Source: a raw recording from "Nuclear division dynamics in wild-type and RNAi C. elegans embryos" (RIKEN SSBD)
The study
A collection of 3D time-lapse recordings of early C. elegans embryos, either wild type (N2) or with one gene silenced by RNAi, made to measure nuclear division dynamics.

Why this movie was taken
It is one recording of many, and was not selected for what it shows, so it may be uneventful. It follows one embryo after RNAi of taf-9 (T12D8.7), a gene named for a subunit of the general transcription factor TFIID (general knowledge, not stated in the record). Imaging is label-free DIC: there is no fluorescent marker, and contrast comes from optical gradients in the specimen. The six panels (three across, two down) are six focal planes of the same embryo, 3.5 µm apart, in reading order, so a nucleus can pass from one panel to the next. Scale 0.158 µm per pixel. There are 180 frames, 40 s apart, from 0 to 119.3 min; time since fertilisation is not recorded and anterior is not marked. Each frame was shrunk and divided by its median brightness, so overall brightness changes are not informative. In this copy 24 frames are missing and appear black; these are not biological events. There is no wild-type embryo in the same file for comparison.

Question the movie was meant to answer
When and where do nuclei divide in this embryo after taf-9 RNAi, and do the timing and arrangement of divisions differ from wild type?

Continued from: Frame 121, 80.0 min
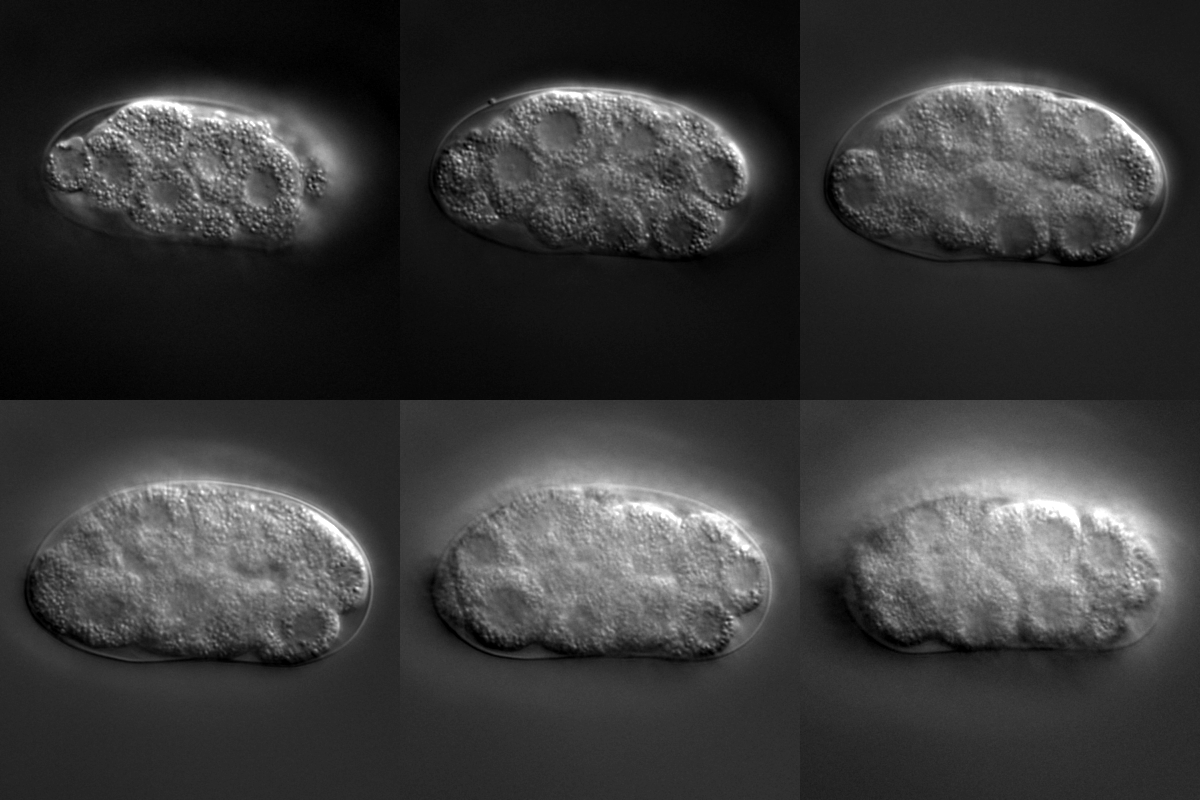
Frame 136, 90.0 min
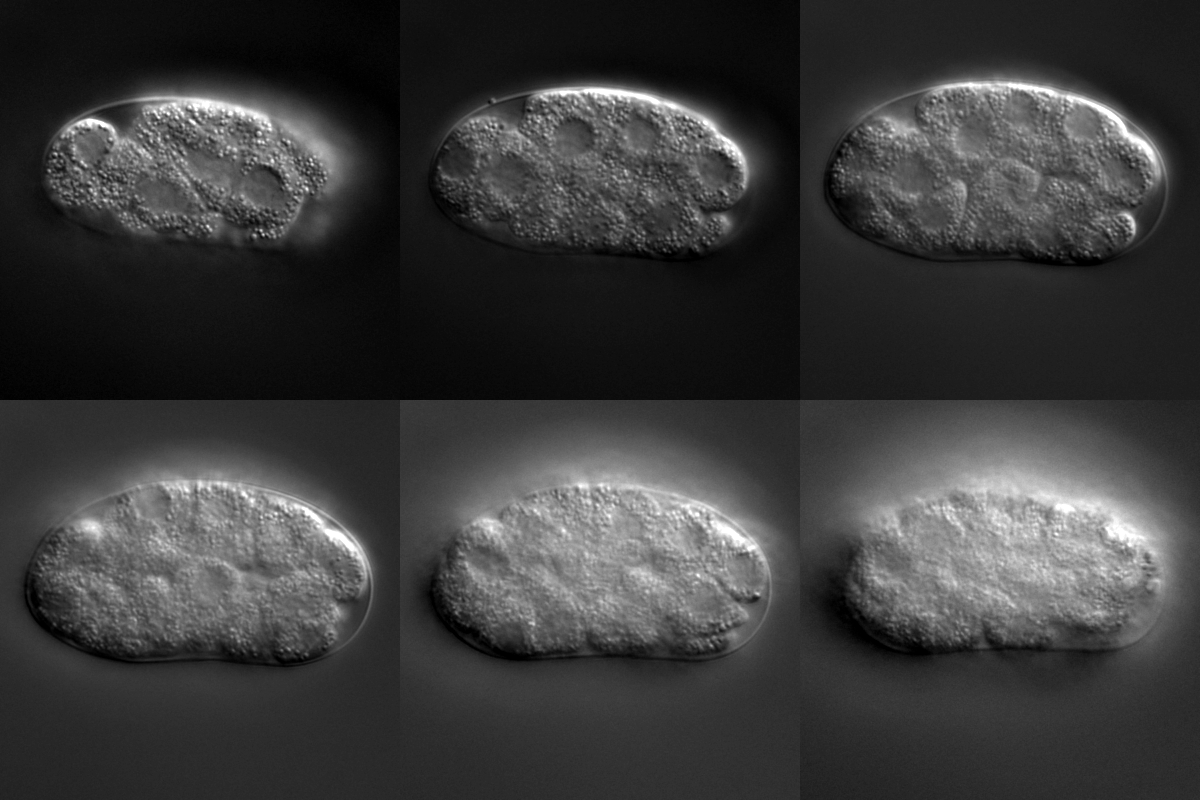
Ea and Ep remain undivided and sink further while the cells around them divide. Ea's nucleus, in the second plane at 80.0 min, is shared by the second and third from about 84 min, and Ep's by 89.3 min; both stay sharply bounded. P4 rounds up and moves about 4 µm forward along the right flank on the ventral surface. Together these strengthen the case for early ingression, perhaps by apical actomyosin contraction drawing neighbours inward, although a broad granular posterior surface stays exposed and no closure is shown.

Meanwhile a large, rounded cell deep on the posterior left, probably a C daughter, loses its nucleus by about 84 min and furrows at 85.3 min, some 26 minutes after C divided. A neighbour ahead of it stretches at 84.0–84.7 min and gives way to smaller profiles with curved boundaries. The AB lineage is starting its fifth round: a ventral-left descendant loses its nuclear outline by 85.3 min and regains a nucleus by 86.6–88.0 min, and another ventral nucleus farther forward is dissolving by 90.0 min. That is 20 minutes or more after the last AB round, a lengthening also normal in wild type.

Ea and Ep are now about 35 minutes old, arguing against premature E-lineage division after taf-9 RNAi.

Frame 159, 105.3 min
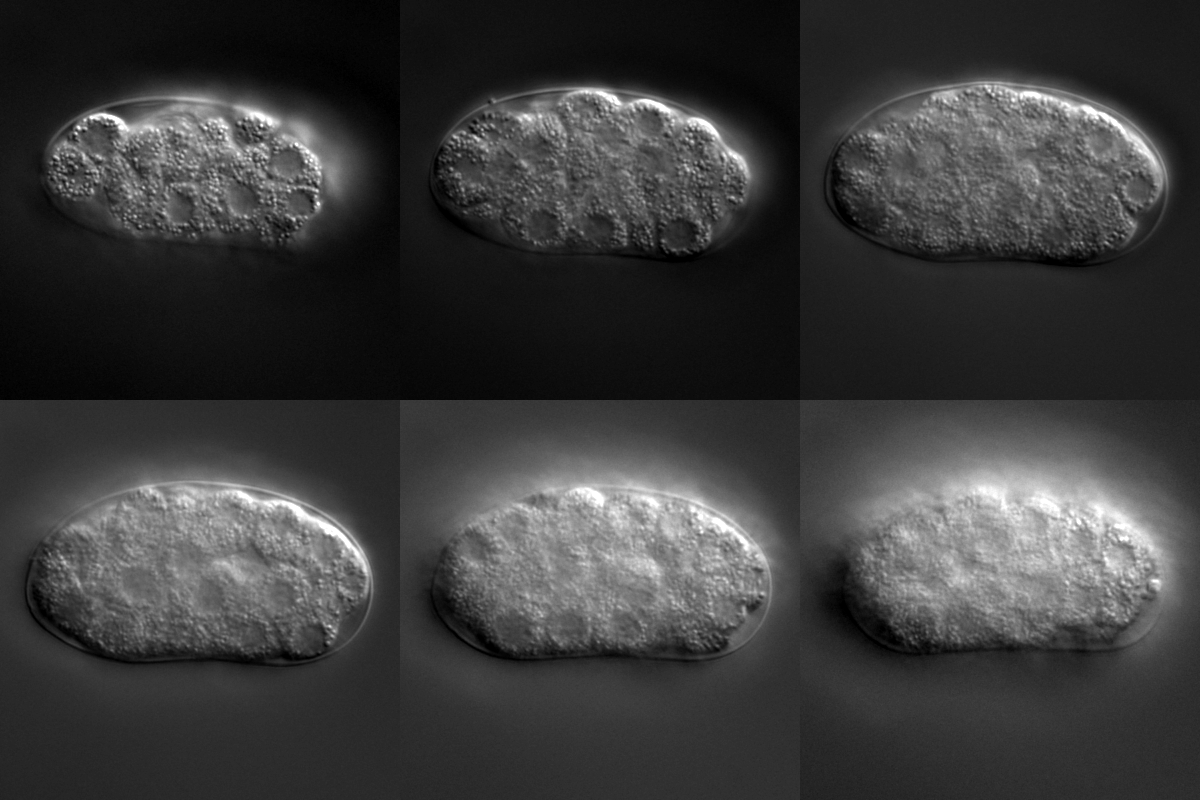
Ea and Ep complete a long cycle inside the embryo and then divide. Ep's nucleus lies in the third plane by 90.7 min and Ea's by 92.7 min, each about 7 µm deeper than when it lay in the first plane, while smaller cells come to occupy the ventral planes above them. Ep's nucleus dissolves by 96.0 min into an oblique clearing, probably a spindle, and Ea's by 97.3 min; a rounded nucleus re-forms in Ep's territory by about 98 min. That is 41–43 minutes after E divided, close to the 40–42 minute cycle reported for wild-type Ea and Ep (PMC4152275). The long cycle and inward move both argue that the endoderm programme is running after taf-9 RNAi. I cannot see the last gap close over them, nor follow all their daughters.

Other ventral divisions lie far from E. In the anterior third, two neighbouring cells lose their nuclei at about 90 and 92–94 min, the second through a long clearing, and two nuclei lie side by side by 95.3 min. By position these are AB or MS descendants. Nuclei line up along the left flank from about 94–97 min, while right-flank cells bulge at 100–105 min, perhaps through new cleavage or rounding. There is no general arrest.

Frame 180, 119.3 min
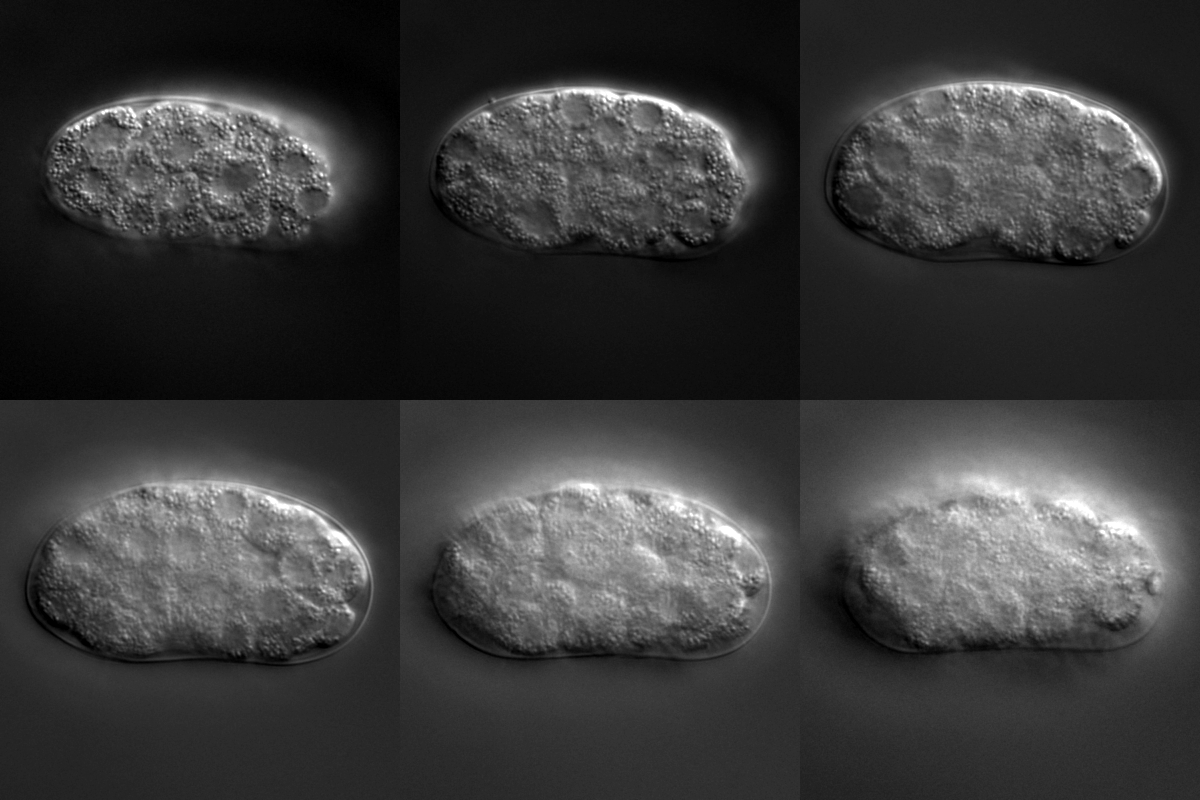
The embryo is entering another spreading round of cleavage as the recording ends. Three left-flank cells keep sharp nuclei through about 112.7 min, but their ordered row is breaking up by 117.3 min. By 119.3 min a drawn-out clearing and a deep notch lie on that flank, suggesting mitosis and rounding or furrowing. If these are AB descendants, some 25–30 minutes separate this from their last round, a lengthening also normal in wild type. Right-flank cells have instead flattened against the shell, and several show bounded nuclei, suggesting interphase.

On the anterior ventral surface at least one nucleus stays bounded through 117.3 min. A large round nucleus or clearing persists deeper near mid-embryo; it already lay there while the nuclei of Ea and Ep were intact elsewhere, so it is not one of their daughters. Presumptive P4 stays on the posterior ventral surface. Its later internalisation fails when zygotic transcription is blocked (PMC4991786), so that test is not reached here.

After taf-9 RNAi, early asymmetries, division order and the long Ea/Ep cycle look normal and no general arrest appears. Later differentiation and P4's entry remain untested, and the strength of the knockdown is unknown.

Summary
The early *C. elegans* embryo divides inside a fixed shell, using maternal products, PAR polarity and lineage-specific clocks to make unlike cells in a set arrangement. Two pronuclei meet within a pseudocleaved zygote (0.0–1.3 min), lose their outlines by 4.0 min and give a larger AB and smaller P1 by 8.7 min. AB furrows at about 20 min and P1 by 22.0 min, one transversely and the other along the axis. The four cells then roll together by 24.0 min. ABa and ABp divide left-right at 32–34 min, EMS by 37.3 min and P2 by 41.3 min. Later AB rounds come at about 46–49 and 63–66 min, from about 84 min into the nineties, and again near the end, each interval longer than the last. MS and E divide by about 55 min, C at 58–59 min and P3 at 65–66 min. MS's daughters divide near 75 min, but Ea and Ep wait, sink about 7 µm inward and enter mitosis only at 96–97 min. Cleavage is continuing at 119.3 min, without general arrest.

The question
The movie answers this for the founder cells and E's daughters. Order, axes and unequal daughters match wild type. Timing is also close: AB furrows about 13.3 minutes after the first furrow, against 12.7 in two wild-type recordings of the same dataset. Ea and Ep lose their nuclei about 42–43 minutes after E's was lost, against about 40 and 44 in one of those embryos, where they also move deeper first. So neither a large delay nor the early E-daughter division seen in embryos that fail to make endoderm (PMC4152275) appears here. Limits remain: one embryo was followed in full, most late AB sisters cannot be traced, temperature is unrecorded and knockdown was not measured, so normal divisions cannot show that TAF-9 is dispensable.

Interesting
1. The four cells roll about the long axis at 22.7–24.0 min while a shell speck stays put. Repacking or cortical torque could cause this; in other work, compression induces rotational cortical flow during cytokinesis (PMC6803361). I am fairly sure of the roll, not its cause or any taf-9 link. Wild-type embryos mounted identically, with labelled cortical myosin and altered compression, would test it.

2. Ea and Ep pause and go inward much as in wild type, although blocking zygotic transcription prevents gastrulation in other work (PMC4991786). Either knockdown was weak, maternal TAF-9 persisted, or these genes need little TAF-9. I am confident of the long cycle, less so of complete closure. Measuring TAF-9 protein and end-1 transcripts in the filmed batch would separate these.

3. Sisters run on different clocks: MS and E divide almost together, yet MS's daughters divide after about 20 minutes and E's after more than 40; C takes about 18 minutes from P2's division and P3 about 25. The timings are fairly certain, the deeper identities less so. Histone-GFP lineage tracing in replicate taf-9 RNAi and control embryos would show whether small shifts exist.

